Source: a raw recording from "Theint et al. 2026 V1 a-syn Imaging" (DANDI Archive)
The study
Thy1-jRGECO1a mice were injected in primary visual cortex (V1) with either alpha-synuclein pre-formed fibrils, which seed aggregates like those in Lewy body dementias, or a control solution. They were then imaged awake through a cranial window over the following months.

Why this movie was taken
It is one of many recordings collected to follow spontaneous and visually evoked activity. This one is 3 months after injection, in front of a black screen with no grating stimulus; the file does not say which injection this mouse received. The field is in upper layers of V1. jRGECO1a brightens in neurons and their processes when they fire; it does not report aggregates. Left: fluorescence. Right: same field, dF/F against each pixel's 30th percentile in this clip, 0% (black) to +88% (white); faint flickering grain is photon noise. Pixels 1.1 µm. The clip is a 59.6 s excerpt (raw frames 1836-2435 of 3000, 10 Hz), 4 averaged per frame, so 0.4 s apart; single spikes and fast kinetics are not resolved. Frames were rigidly aligned; motion in depth and bleaching are uncorrected. The excerpt was not chosen for content. Orientation may be rotated or mirrored.

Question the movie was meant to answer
Which cells show spontaneous activity in this field, when, and how strongly?

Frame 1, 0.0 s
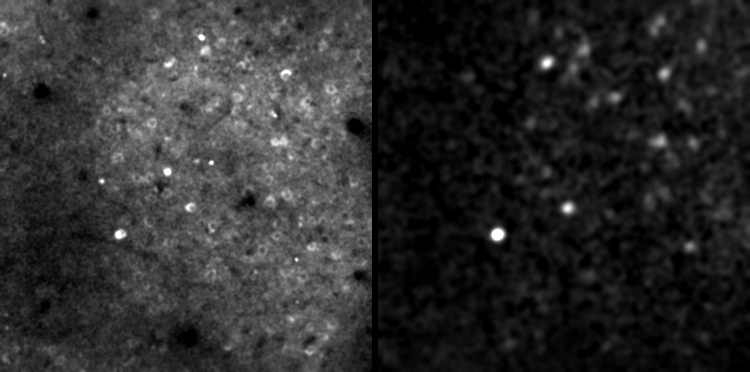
This is a population of excitatory neurons in upper-layer V1 of an awake mouse. Thy1 drives jRGECO1a mostly in pyramidal cells, whose many somata appear as rings because the indicator is largely kept out of the nucleus. The grainy haze between them is neuropil, meaning dendrites and axons too fine to resolve, and the dark unlabelled gaps are probably blood vessels. When a neuron fires, voltage-gated channels admit calcium and jRGECO1a brightens, then fades within a few tenths of a second as calcium is cleared: in anaesthetised Thy1-jRGECO1a mice the V1 half-decay was 0.11-0.18 s (PMC6181368). With only a black screen, firing should reflect recurrent cortical input and behavioural state more than visual drive. The recording asks how that spontaneous firing is distributed three months after injection; this field alone cannot say whether fibrils were given.

Activity is sparse now. Three somata reach the top of the dF/F scale, one clearly exceeding it, and a handful, mostly in the better-labelled half, are modestly raised. They were already active when the clip began, so their onsets are unseen. Most ring-shaped somata sit near baseline. Several very bright compact bodies show no dF/F rise, so they are not bursting. jRGECO1a accumulates in lysosomes as bright, weakly responsive spots (PMC4846379), which is one likely source; high expression or autofluorescence are others.

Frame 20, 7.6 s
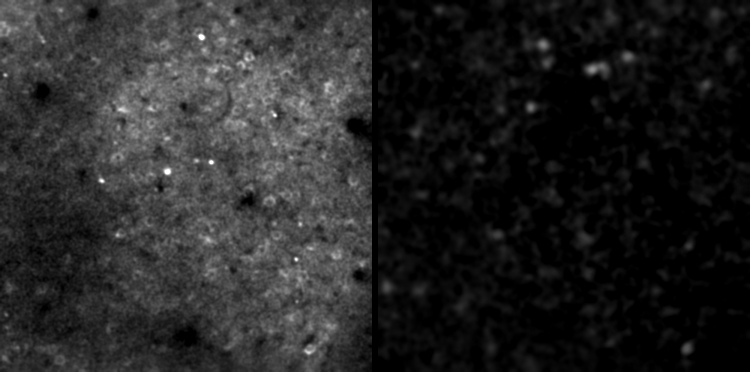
Several pyramidal neurons fire together near 3.6 s, the strongest event of this interval. Four somata reach or approach the top of the dF/F scale in that frame: the brightest cell of the opening, the second opening cell, a vividly ringed cell beside a steady bright body and a neighbour lying between them. Diffuse signal rises across the field at the same time, so dendrites and axons probably share the recruitment, perhaps through recurrent or arousal-related input. By 4.4 s the group has faded and the image is smeared, as if the animal moved.

The brightest opening soma had dropped to about 40% by 1.2 s and stayed there for over a second with its ring visible. The indicator clears faster than that, so the cell was probably still spiking at a low rate before its next burst at 3.2 to 4.0 s.

The second cell fires again at 6.4 s, with a quiet gap since 4.0 s. Other cells take single turns: one beside a steady bright body at 4.4 to 6.0 s, and one in the upper field from 6.4 s that is still modestly raised at 7.6 s. Firing is therefore brief in most cells but recurs in a few.

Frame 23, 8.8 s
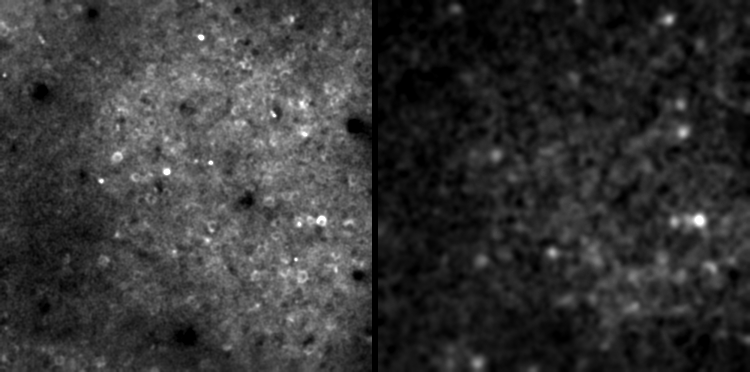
The network falls almost silent at 8.0 s, then appears to recruit many neurons together. One soma flares alone at 8.4 s: it is the brightest cell of the opening, active again. By 8.8 s it has faded and a different scattered set is up, led by a soma at the top of the dF/F scale with weaker signals right beside it. Diffuse signal climbs too, most in the well-labelled region around and below that soma, as expected if local dendrites and axons share a burst of recurrent or arousal-related input.

Depth motion is a serious rival. Between 7.6 and 8.8 s, several ring-shaped somata and small dark gaps appear or vanish in the fluorescence, as if the plane had shifted. The 8.4 s soma's loss within 0.4 s does not by itself need such a shift, because Thy1-jRGECO1a can lose most of its signal in that time. Arousal or movement could drive both firing and brain displacement, so some of the turnover may be somata crossing the focal plane.

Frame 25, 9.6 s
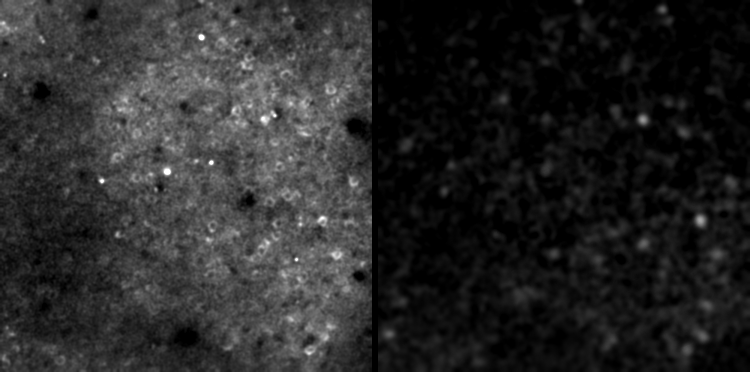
The shared rise breaks up quickly, leaving only a few neurons with raised calcium. The leading soma is strongest at 9.2 s, then dims by 9.6 s but remains clearly elevated. This is the best candidate here for a real burst followed by calcium clearance, because its ring can still be seen in the fluorescence as it fades. A second soma, already raised at 8.8 s, also peaks at 9.2 s and has nearly gone by 9.6 s, so the two peak together but their activity ends at different rates. One soma beside a steady bright body is newly up at 9.6 s, as most others fall.

Diffuse signal drops across almost the whole field between 9.2 and 9.6 s, even where labelling is sparse. Neuropil activity may have ended, but different ring-shaped somata come into view, so depth motion probably contributed. That weakens the earlier reading of broad recruitment and leaves the late soma's firing uncertain.

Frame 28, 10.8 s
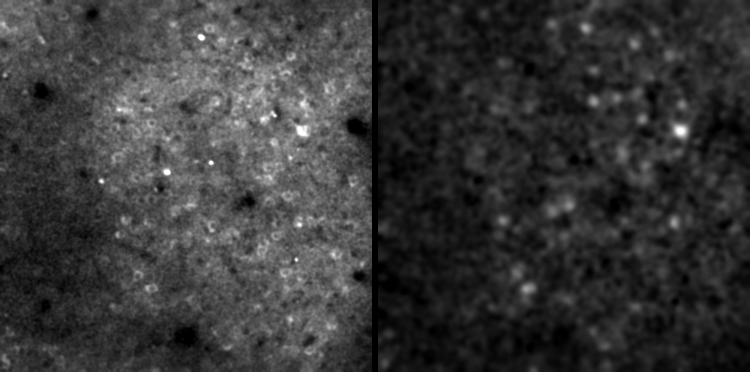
Several neurons fire one after another after an abrupt change of plane. The ring pattern and the small dark gaps differ sharply between 9.6 and 10.0 s, then stay fairly alike through 10.8 s. Over those three later frames diffuse signal goes high, low and high again. Because it swings while the plane is comparatively steady, the haze is not simply a sign of focus, and activity in fine dendrites and axons could well be part of it.

Individual cells show real calcium changes. The soma beside the steady bright body, doubtful at 9.6 s, reaches the top of the scale at 10.4 s and is still clearly raised at 10.8 s. A neighbour goes from faint at 10.0 s and absent at 10.4 s to the top at 10.8 s, bright in fluorescence too, so it probably fired a strong burst within that 0.4 s. Another, near the top at 10.0 s, is the second cell of the opening, active again; it is low at 10.4 s and modest at 10.8 s. The former leading soma has faded by 10.4 s, as calcium clearance predicts. The weaker spots at 10.8 s cannot yet be counted as shared firing.

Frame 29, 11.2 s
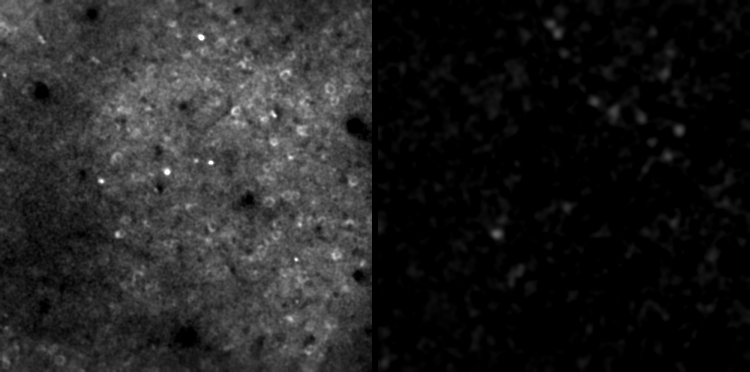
The population goes quiet within 0.4 s, with no clear sign of new firing. Diffuse signal falls nearly everywhere, including the poorly labelled side. The ring pattern changes only a little more than it usually does between neighbouring frames, so a simultaneous end to neuropil activity is a reasonable explanation, although depth motion cannot be excluded.

The soma that topped the scale at 10.8 s is now only modestly raised, a ring around a dark nucleus rather than a filled-looking body. So large a fall in 0.4 s is what fast calcium clearance in Thy1-jRGECO1a neurons predicts, though sectioning at a slightly different level may add to it. A few neighbours stay weakly elevated despite the lower background, which fits a little residual calcium or continued spiking. One soma away from this group stands out more sharply: it is the opening leader, its ring in place and its calcium modestly raised.

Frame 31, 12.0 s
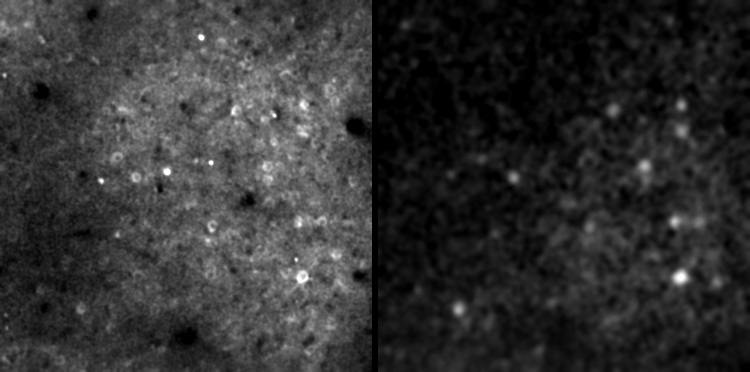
One pyramidal neuron very probably fires a fresh burst at 11.6 s. Its ring is already visible in the preceding frames with little dF/F, then brightens to most of the dF/F scale, is about half as bright at 12.0 s and close to baseline by 12.4 s, with the ring still in place. A cell fading in view like this has cleared calcium rather than left focus; the spread of the decline over two frames suggests its spiking tapered off.

At 12.0 s another soma reaches the top of the scale with a strikingly bright ring. It was faintly raised at 11.6 s, so firing is likely, though coming into focus may exaggerate its rise. Several scattered somata and diffuse signal, mainly in the lower half of the field, rise with it. Some rings appear as others vanish, so shared recruitment is unproven. The opening leader, modestly raised at 11.2 and 11.6 s, drops to a weak signal here, either because its spiking stopped or because the plane moved.

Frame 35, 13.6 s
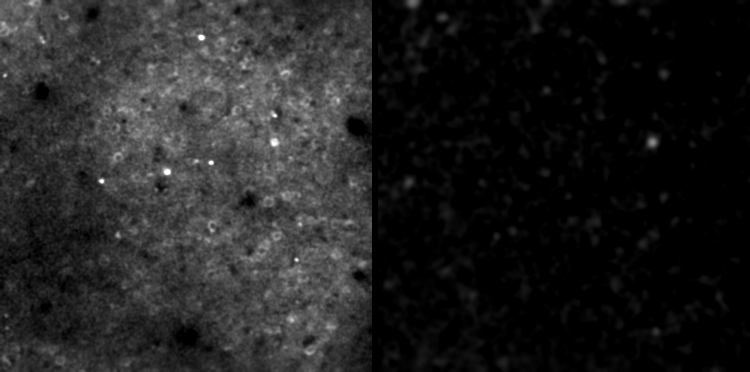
The population shows little firing that can be trusted here, and by 13.6 s its calcium signal is close to baseline almost everywhere. The soma that led at 12.0 s is down to a weak signal by 12.4 s, along with its bright ring and most of the other raised cells. Thy1-jRGECO1a loses half its signal in under 0.2 s in anaesthetised V1 (PMC6181368), so ordinary calcium clearance can explain this; some cells may also have slipped from focus.

Two other somata rise at 12.8 s, one with a clear bright ring, and both are lost by 13.2 s. The plane also shifts into 12.8 s, so each could be a short burst or a cell passing through focus. One compact body near a steady bright spot is raised at both 13.2 and 13.6 s. It looks filled, with no dark nucleus, and is strikingly bright in fluorescence for so modest a dF/F. That fits sustained firing, but also a steadily bright cell drifting into focus. Its persistence while the diffuse signal collapses argues against a field-wide brightness change.

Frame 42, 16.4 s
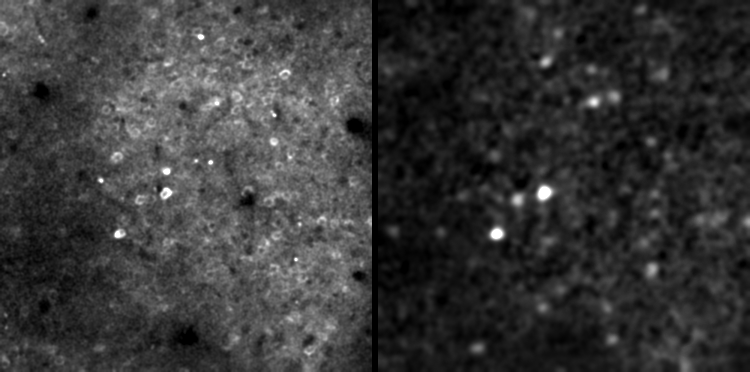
The population moves from near silence to renewed, shared firing. Apart from the compact body of 13.6 s, calcium stays near baseline through 14.4 s. One pyramidal soma is then clearly raised from 15.2 to 16.0 s and weaker by 16.4 s with its ring visible throughout. Lasting about a second, this is probably repeated spiking rather than one short burst, and it survives a marked change of plane near 15.2 to 15.6 s.

By 16.4 s two somata are well above the dF/F scale. One is the opening leader, already modestly raised at 16.0 s, so its climb supports real firing. The other, beside a steady bright body, appears within 0.4 s with a vivid ring, and a cell lying between them comes up in the same frame. These three also rose together at 3.6 s, so they may share input. The field looks unusually like it did at 3.6 s, however, so a returning plane may help reveal them together. Diffuse signal rises over about 1.2 s, fitting growing neuropil activity, perhaps with arousal.

The compact body fluctuates at a modest level and still looks filled.

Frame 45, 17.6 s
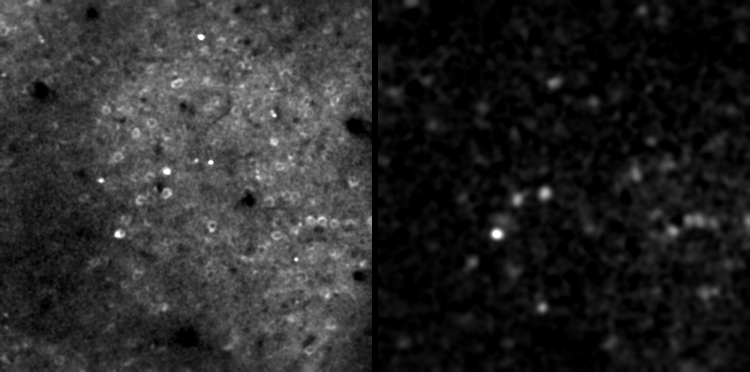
One pyramidal neuron is sustaining its firing while most of the surrounding activity fades. Of the two somata at the top of the dF/F scale at 16.4 s, the opening leader stays at the top in every frame to 17.6 s, its ring in place. Signal from a single burst should halve in under 0.2 s in these mice (PMC6181368), so repeated spikes must keep admitting calcium.

The other, beside the steady bright body, falls to about half scale by 17.2 s and strengthens again at 17.6 s. The cell between them dips and recovers with it. They could be firing again together, or a small depth movement could dim both.

A soma in a row of rings rises from modest at 16.8 s to the top at 17.2 s, then is modest but still visible at 17.6 s: a short burst.

Diffuse signal drops by about half between 17.2 and 17.6 s, while the ring pattern is among the steadier stretches of the clip. That favours neuropil activity ending, and supports the reading of the build-up as a real rise in fine dendrites and axons.

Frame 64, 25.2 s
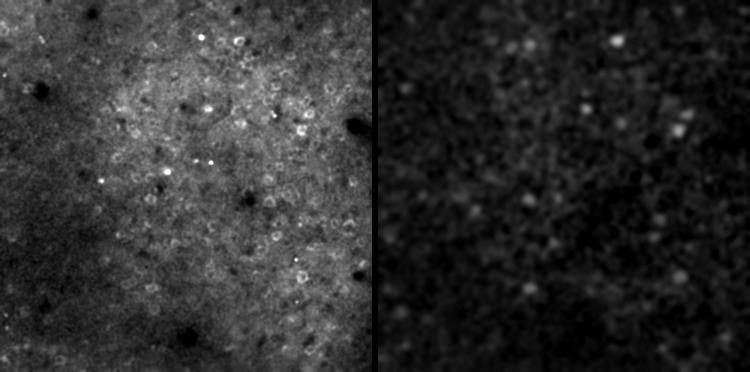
One pyramidal neuron fires a clear burst near 20.0 s, before the network goes quiet and modest signals return. Its ring is visible with little dF/F from 17.6 to 19.6 s, goes above the scale at 20.0 s and is still visible at about 40% by 20.4 s and near baseline by 20.8 s. A soma beside it is also raised, with a short extension that could be a dendrite, and the cell in the row of rings reaches the top again. Diffuse signal rises with them, and dips within 0.4 s. The plane shifts somewhat too, but the first cell's ring stays in view, so its burst is real.

The opening leader ends its long active period gradually: about 75% at 18.0 s, a small rebound at 18.8 s and weak by 19.2 s, as expected of spiking that tapers off. A soma near the lower edge of the field reaches the top of the scale at 18.0 s.

Two other somata are raised around 22.8 s, lost at 24.0 s and raised again by 25.2 s. One stays up through 23.2 s and returns before the other, so they are not tightly paired; refiring and return of the plane both remain possible. The broad haze at 25.2 s does not establish population recruitment.

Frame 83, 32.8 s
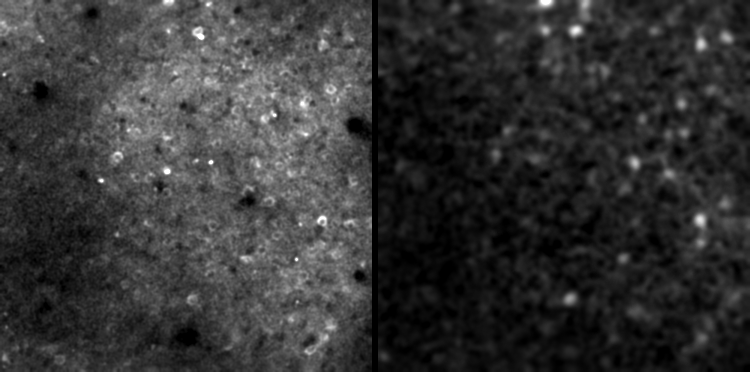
Individual pyramidal neurons fire strong bursts in succession, giving clean evidence that activity passes between cells. After near silence at 26.4 s, the opening leader goes from baseline at 26.8 s to above the dF/F scale at 27.2 s, stays there at 27.6 s and declines in steps to about a third by 28.8 s with its ring in view: a burst whose spiking tapers. A second soma peaks at 27.6 s and is down to a weak signal by 28.0 s. A third is at the top at 28.4 and 28.8 s, and about half that at 29.2 s. A fourth holds the top at 31.6 and 32.0 s and is modest by 32.4 s.

The second soma lines up with a thin, beaded active process at 27.6 s. This is probably its dendrite, filled with calcium as spikes spread back from the soma, though a passing process is possible. Its ring is visible at low signal at 28.0 s and again at 32.0 s, and it brightens strongly at 32.8 s, so it very probably fired again.

By 32.8 s several other somata are raised, mostly in the upper half, and diffuse signal has been high for over a second. Shared recruitment is plausible but unproven.

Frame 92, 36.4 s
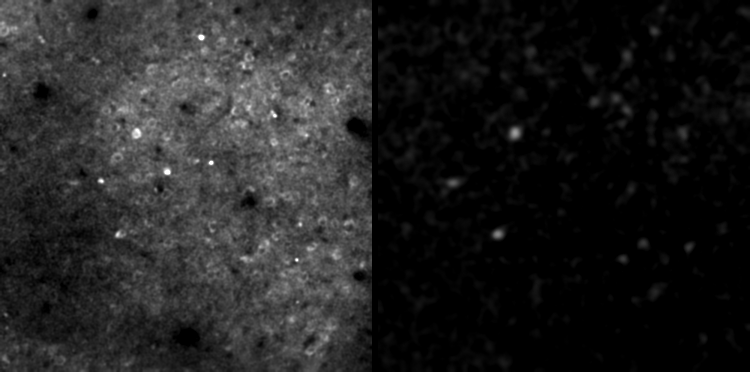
Pyramidal neurons keep firing brief bursts at different times, and one gives a graded decay. A soma beside the dark, probable vessel is at the top of the dF/F scale at 33.6 s, weaker at 34.0 s and faint at 34.4 s, its ring staying in the same place. That fits calcium clearance with spiking tapering off rather than loss of focus, although its ring was not seen before 33.6 s.

A beaded active process at 33.6 s is probably a dendrite carrying spike-driven calcium, though no parent soma is clear. Three clustered somata reach the top at 35.2 s and are all lower by 35.6 s, so shared input is possible but unproven. As they fall, two further somata top the scale at 35.6 s.

Another soma, already raised at 34.8 s, is modest at 35.2 s, near the top at 35.6 and 36.0 s and still raised at 36.4 s. It looks filled and very bright, suggesting sustained spiking. The opening leader is bright again at 33.6 to 34.0 s, with a short dendrite-like extension, and returns modestly by 36.0 s.

At 36.4 s diffuse signal collapses even where labelling is sparse. Neuropil activity may have stopped, or the plane may have moved; several cells stay raised, so the population is not silent.

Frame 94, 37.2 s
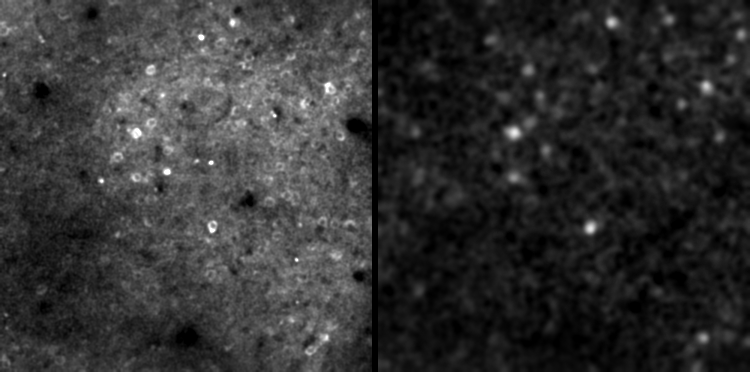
One pyramidal neuron begins a fresh burst here. Its ring is visible at 36.4 s with no dF/F, is clearly raised at 36.8 s and nears the top of the scale by 37.2 s, a vivid ring around a dark nucleus. The two-step climb in one place suits calcium accumulating over repeated spikes.

Another soma, bright at 36.4 s, is faint at 36.8 s in both fluorescence and dF/F, then returns brighter at 37.2 s. Thy1-jRGECO1a can clear within 0.4 s, and the plane at 36.8 s resembles 37.2 s more than 36.4 s, so this cell probably paused and fired again; a brief loss of focus is possible. A third, the opening leader, fades from modest to faint to near baseline over 0.8 s, slower than the indicator itself, so its spiking probably tapered.

Several scattered somata appear at 37.2 s while diffuse signal recovers, first mainly in the upper half and then across the field. Returning neuropil activity or a tilted depth movement could cause this, so joint recruitment remains unproven.

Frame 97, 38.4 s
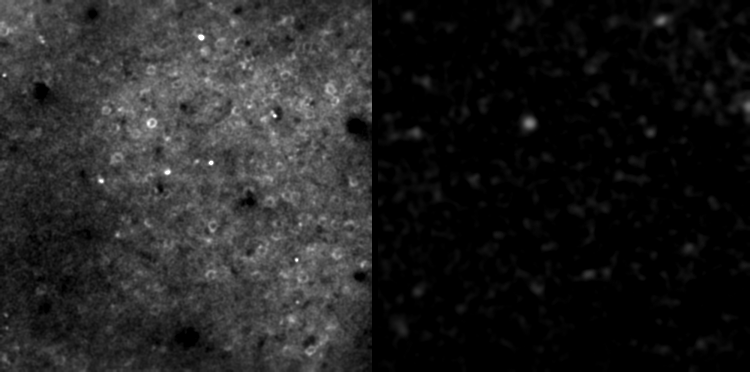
One pyramidal neuron keeps its calcium raised while the neighbours that were active at 37.2 s fall silent, so it is probably still spiking. Its soma is only modestly raised at 37.2 s, brighter by 37.6 s and still raised at 38.4 s, with a vivid ring. Diffuse signal falls, partly recovers and falls again over that time, so a field-wide change cannot explain its persistence.

A soma toward the dark, probable vessel peaks at 37.6 s, weakens at 38.0 s and is near baseline by 38.4 s. Its ring stays visible, so this is calcium clearance after a burst.

The two somata leading at 37.2 s drop to weak signals by 37.6 s, and the ring of the one that began its burst at 36.8 s remains in view at baseline through 38.4 s. The plane changes very little between 37.2 and 37.6 s, so these are real ends of firing; the indicator is fast enough for such a fall. Diffuse signal drops with them, which then most simply reflects quieter dendrites and axons. By 38.4 s activity is again sparse.

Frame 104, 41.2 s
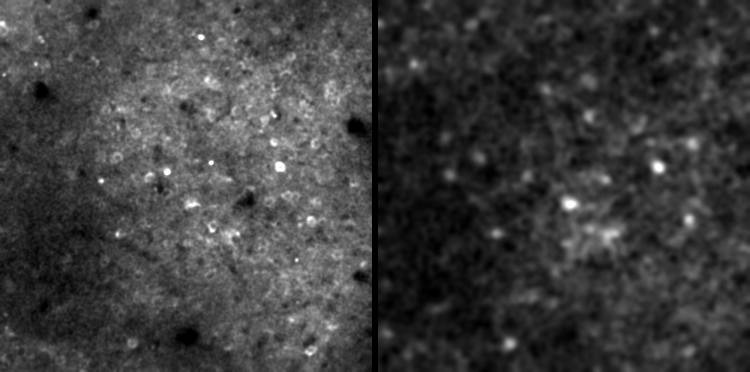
Several pyramidal neurons fire brief, partly overlapping bursts, then a second strong set appears as the tissue shifts in depth. The soma that led at 38.4 s drops to a weak signal at 38.8 s and stays low, with only a faint ring, until a modest return at 40.0 s. Its ring dims with its calcium, so it need not have left focus.

At 40.0 s three somata in the better-labelled half are raised. One is the cell that peaked at 37.6 s: it reaches the top of the scale at 40.4 s and is faint by 40.8 s, its second burst in three seconds. A second rises and falls more gently in place. Both keep their rings, which supports short bursts. Another soma stays modestly raised throughout, probably with continued spiking.

By 41.2 s two different somata top the scale, one of them the second cell of the opening. Their calcium is raised, but many rings and dark gaps change at once, so the 0.4 s jump does not time their firing. Diffuse signal rises field-wide to its highest level in the clip so far, and the patch near one leader is brighter than its surroundings, perhaps from active local dendrites and axons.

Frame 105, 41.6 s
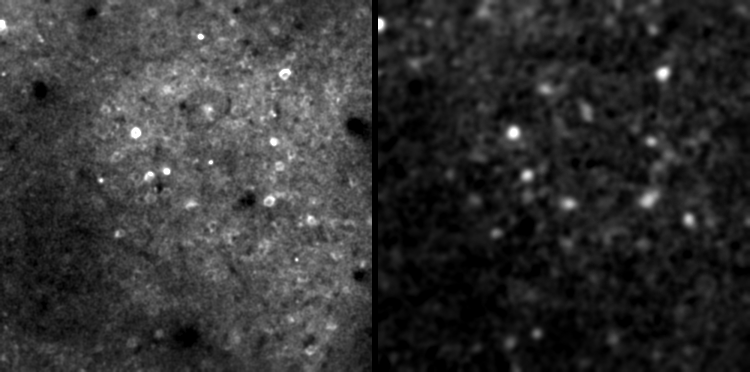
Activity is handed over between pyramidal neurons while the plane stays comparatively steady, so this 0.4 s step is one of the more trustworthy in the clip. Two somata newly at the top of the scale, one filled and one a vivid ring, fire: the faint outline of each was already visible at 41.2 s and earlier, with little dF/F. Of the cells active at 41.2 s, the second cell of the opening is dimmer but still clearly raised, which suits calcium clearance with some continued spiking. Another, in the row of rings, stays about as bright even as diffuse signal falls, so it probably keeps spiking.

The other leader falls from a filled, very bright body to a ring with little dF/F. In mice with this transgene that is quick but not too quick for calcium clearance.

The brighter patch near the first leader fades with the general haze. With the plane steady, that is what locally active dendrites and axons would do when their firing stops.

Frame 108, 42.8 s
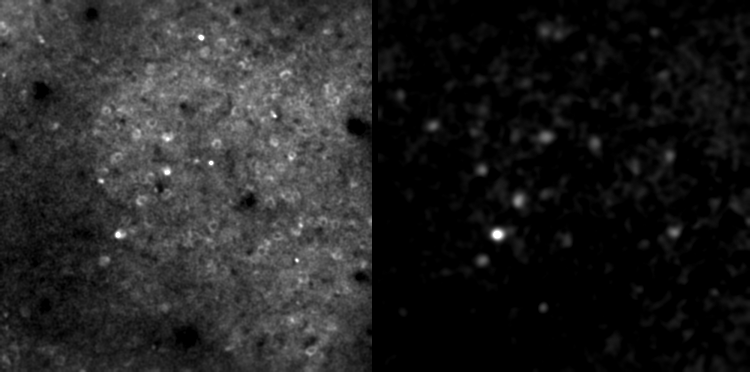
One pyramidal neuron, in the sparsely active area next to the poorly labelled side, fires repeatedly while the rest of the population dims. It is the opening leader. Its soma climbs from modest at 41.6 s to above the dF/F scale by 42.8 s, staying in place as diffuse signal falls. Calcium building up over successive spikes explains this stepwise rise, and the plane is steadier over these frames than almost anywhere in the clip.

The two somata newly bright at 41.6 s hold the top of the scale through 42.0 s, dim at 42.4 s and are near baseline by 42.8 s, with faint rings still visible. These are real bursts followed by calcium clearance. A third soma, first bright at 42.0 s, fades similarly.

Two neighbours flare at 42.4 s; one remains modest at 42.8 s, while the other has cleared. They are the cell beside the steady bright body and the cell between it and the leader, the same three that rose together at 3.6 and 16.4 s. The field also looks much as it did at 16.4 s, so shared input and the return of a particular plane are both possible. The soma in the row of rings has fallen silent by 42.0 s.

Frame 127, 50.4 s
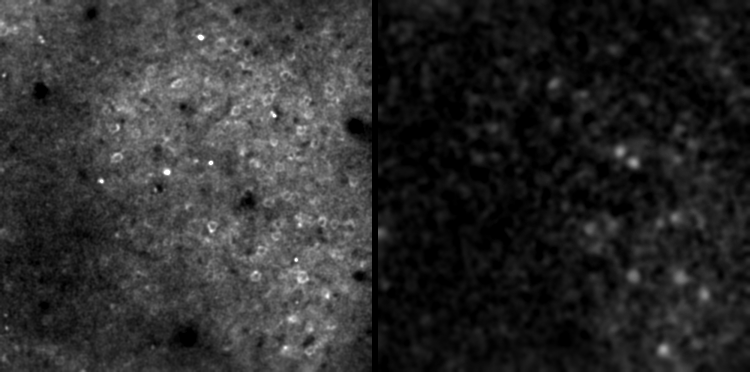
Pyramidal neurons fire several strong, brief bursts either side of a quiet spell from about 45.6 to 47.2 s. The opening leader is still above the scale at 43.2 s, about half that at 43.6 s and near baseline by 44.0 s, a graded decline in place as its repeated firing ends. A soma near the probable vessel bursts at 43.6 s and halves by 44.0 s, and another is strongly raised from 43.2 to 44.0 s as diffuse signal falls.

Single cells break the silence: one tops the scale alone at 47.6 s. At 48.4 s two somata go above the scale together while two in the row of rings also rise. One of the first pair shows a clear ring at baseline at 48.0 s and again from 49.2 s, so its burst is real even though the plane shifts at 48.4 s. A further soma bursts at 49.6 to 50.0 s. One toward the poorly labelled side has a vivid ring and raised dF/F from 49.2 to 50.0 s, then is near baseline by 50.4 s with its ring still visible, as calcium clearance predicts.

By 50.4 s other somata are modestly raised, including a close pair, and diffuse signal is high in the lower well-labelled region, perhaps from local neuropil activity.

